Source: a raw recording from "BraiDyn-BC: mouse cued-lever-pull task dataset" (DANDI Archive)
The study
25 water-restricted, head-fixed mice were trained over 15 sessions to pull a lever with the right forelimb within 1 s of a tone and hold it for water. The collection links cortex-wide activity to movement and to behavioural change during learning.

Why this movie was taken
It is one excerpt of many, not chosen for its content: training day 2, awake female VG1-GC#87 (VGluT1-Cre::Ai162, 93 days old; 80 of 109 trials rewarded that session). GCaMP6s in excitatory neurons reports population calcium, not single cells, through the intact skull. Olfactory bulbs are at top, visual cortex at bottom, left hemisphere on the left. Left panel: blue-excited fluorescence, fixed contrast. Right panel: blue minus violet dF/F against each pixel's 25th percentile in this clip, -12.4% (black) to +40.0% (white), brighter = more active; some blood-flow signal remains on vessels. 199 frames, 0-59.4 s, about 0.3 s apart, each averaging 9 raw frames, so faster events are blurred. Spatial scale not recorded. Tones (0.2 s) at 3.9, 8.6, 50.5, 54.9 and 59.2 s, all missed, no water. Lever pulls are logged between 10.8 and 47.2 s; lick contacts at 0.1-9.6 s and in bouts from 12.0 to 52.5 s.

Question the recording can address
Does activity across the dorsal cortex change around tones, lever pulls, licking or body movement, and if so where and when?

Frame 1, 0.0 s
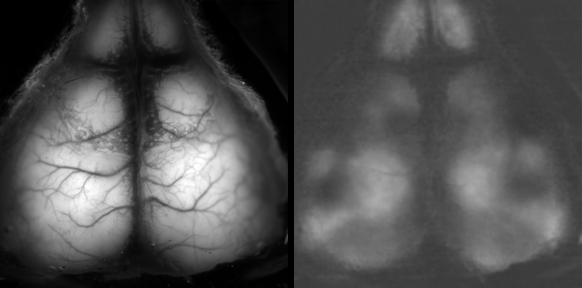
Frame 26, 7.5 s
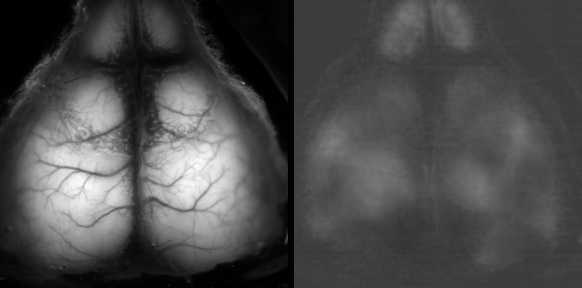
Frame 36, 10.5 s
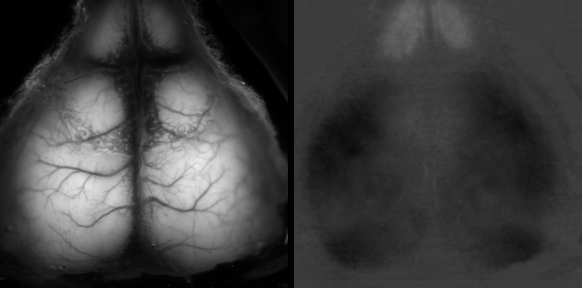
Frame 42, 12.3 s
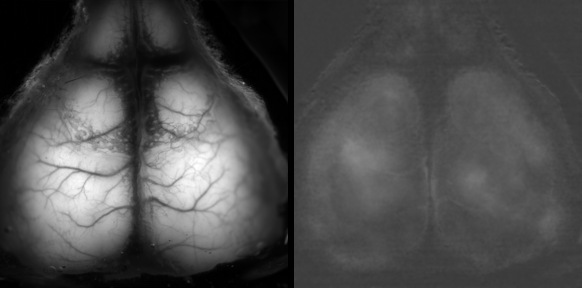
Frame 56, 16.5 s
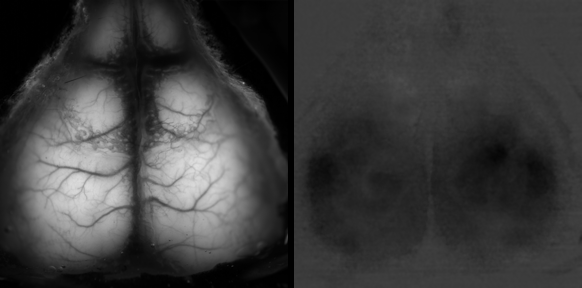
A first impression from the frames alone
Whisker and limb parts of the body map trade places like a seesaw. Seen: when limb-parietal cortex is bright, a lateral patch on each side is often the dimmest part of the active cortex (0.0-3.3, 47.4, 52.5 s; weak at 42.6-42.9 s). At pull onsets the pattern flips: lateral patches are bright beside a dark limb core (18.0, 24.9, 36.9, 45.6 s). Both signs are nearly mirror-symmetric, so neighbouring parts of one sensory map look opposed on both sides at once. Inference: the animal may alternate between a whisking/reaching mode and a limb-loading mode, or the fields may compete through inhibition or thalamic gating. Area identities are estimated from position.

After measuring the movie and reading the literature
Whisker and limb cortex are staggered, not opposed
Around lever pulls, a side patch of mouse cortex (probably whisker) and a more central patch (probably limb) mostly brighten and dim together, but the side patch tends to rise 0.1-0.2 s earlier and fade sooner, so single frames can look like a seesaw.

First, what is missing or adverse: whisker movement, atlas registration and 30-Hz timing could not be tested; logged behaviour did not predict the lateral-minus-core difference in cross-validation (R2 0.02); and the lag in this movie is only the 90th percentile of matched cortical pairs.

The first reader saw two mirror-symmetric patterns: a bright central parietal core with a dim lateral patch, and the reverse at pull onsets. Both are there. At 0.0 s the cores stand near 19% and the lateral patches near 3%; at 18.0 s the cores are near 0% and the lateral patches at 11-15%. The difference agrees between hemispheres (r=0.93) and persists in uncorrected blue fluorescence. Frame averaging, excerpting or noise would not make such patterns.

The seesaw reading does not hold as stated. The traces mostly rise and fall together (r=0.70 left, 0.79 right). That is looser than most cortex at the same distance (median 0.91). The relation is negative only after global-mean removal: -0.66 on the left, beyond the matched null, and -0.31 on the right, within it. Opposite-sign steps exceed the matched median (17% and 14% against 6%), so a small opposed component remains possible, mainly in this mouse: both its task movies show it, while its resting movie and the three other mice do not.

At pulls, cortex in this movie sinks and then recovers unevenly. The lateral patch reaches half-rise before the core in 6 of 9 pulls (core first in 2, one tie; median 0.16 s, or 0.08 s in blue alone). Across six movies it is first in 38 pulls and second in 12, though pulls within a movie are not independent and one mouse shows the reverse in frame-wise correlation. The core holds its rise longer than the lateral patch in all five task movies. With amplitudes matched, the early-lateral, late-core shift is positive in 8 of 9 pulls here and significant in four of five other movies; the resting movie has two pulls and cannot be tested. Medial frontal cortex also leads the core, so the lateral patch is not special.

Seen: staggered, same-direction signals. Untested: why. Whisking, face movement or arousal before limb feedback is a natural inference, and the source reports nose and forepaw moving before pull onset in one session. Slow shifts, core-dominant in early licking and lateral-dominant after 53 s, may reflect behaviour or drift. Inhibition or thalamic gating is neither shown nor needed.

The nearest paper opened, PMC10120783, reports a broad rise at locomotion onset and then S1-dominant steady walking. What is left here is a small lateral-first, faster-fading tendency at lever pulls in four mice, a modest case of a known kind.

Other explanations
1) Competition by inhibition or thalamic gating (about 7%). For: left residual correlation, excess opposite-sign steps, same mouse on day 12. Against: positive raw correlation, right side inside the null, no consistent negative relation in 3 other mice or at rest. Mechanism cannot be tested here.
2) Behavioural modes lasting seconds (about 50% as an added contributor). For: lick-only frames -4.6 and no-pull/no-lick frames after 47.5 s +4.2 (lateral minus core). Against: one early and one late epoch; logged-behaviour regression failed in cross-validation for the difference (R2 0.02) and lateral (0.05), core 0.55. Residuals still correlate at 0.60, or -0.36 after the global is removed. Drift could also contribute.
3) Global-mean removal or display contrast (about 10% as full cause). It helps to create the negative correlation; both patterns exist in uncorrected values.
4) Blood flow/violet subtraction (about 10%). Violet supplies about half of the onset difference and half of the lag; the flip stays in blue alone.
5) Frame averaging: 9 raw frames per frame cannot create the spatial patterns, but blurs the lag. Event selection: pulls were chosen by eye for a preceding gap; the 59-s excerpt gives few.
6) Motion, focus, bleaching (<5%): mirror-symmetric and event-locked.

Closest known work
PMC12307678 (passages opened): same dataset; area-specific pull-aligned time courses; no barrel-limb comparison in passages read.
PMC10120783 (passages opened), nearest: wide-field calcium at locomotion onset; cortex-wide rise at start, S1 nodes largest in steady walk, lateral parietal (probably barrel) nodes distinct, mice tending to whisk as they start. Same: broad start, then S1-dominant phase. Differs: locomotion, no measured barrel-to-limb lag. Left as new: only a small lateral-first tendency and faster fading at lever pulls.
PMC8385384 (passages opened): flow ends in sensorimotor cortex during spontaneous movement; one mouse, no barrel-limb contrast.
PMC11136495 (passages opened): whisk and walk+whisk neuron groups; no alternation.
PMC8285666 (passages opened): whisker cue excites whisker cortex while orofacial cortex is suppressed in trained mice; real opposition, but cue- and learning-dependent and not limb.
PMC7026117 (passages opened): separate limb and barrel spontaneous motifs in voltage imaging.
PMC7332290 (passages opened): hindlimb and barrel signals against body-part movement.
PMC6768091 and PMC6608481 could not be opened.

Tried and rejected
My first repeat test (unscaled onset-minus-late) mixes timing with amplitude, because the core response is larger in other movies; replaced by amplitude-matched and per-pull latency tests. Matched-distance nulls: correlation (500 pairs), opposite-sign steps (500), lag (300 left-hemisphere pairs). ROI jitter: partial correlation left -0.68 to -0.55 and right -0.46 to -0.15 under one test's columns (5th/50th/95th: left -0.68/-0.62/-0.55, right -0.46/-0.27/-0.15). Blue-only repeats. Behaviour regression and low-pass model did not help. ROIs in other movies were placed by eye from activity and post-pull maps, biasing the size of lateral dimness there. No atlas registration.

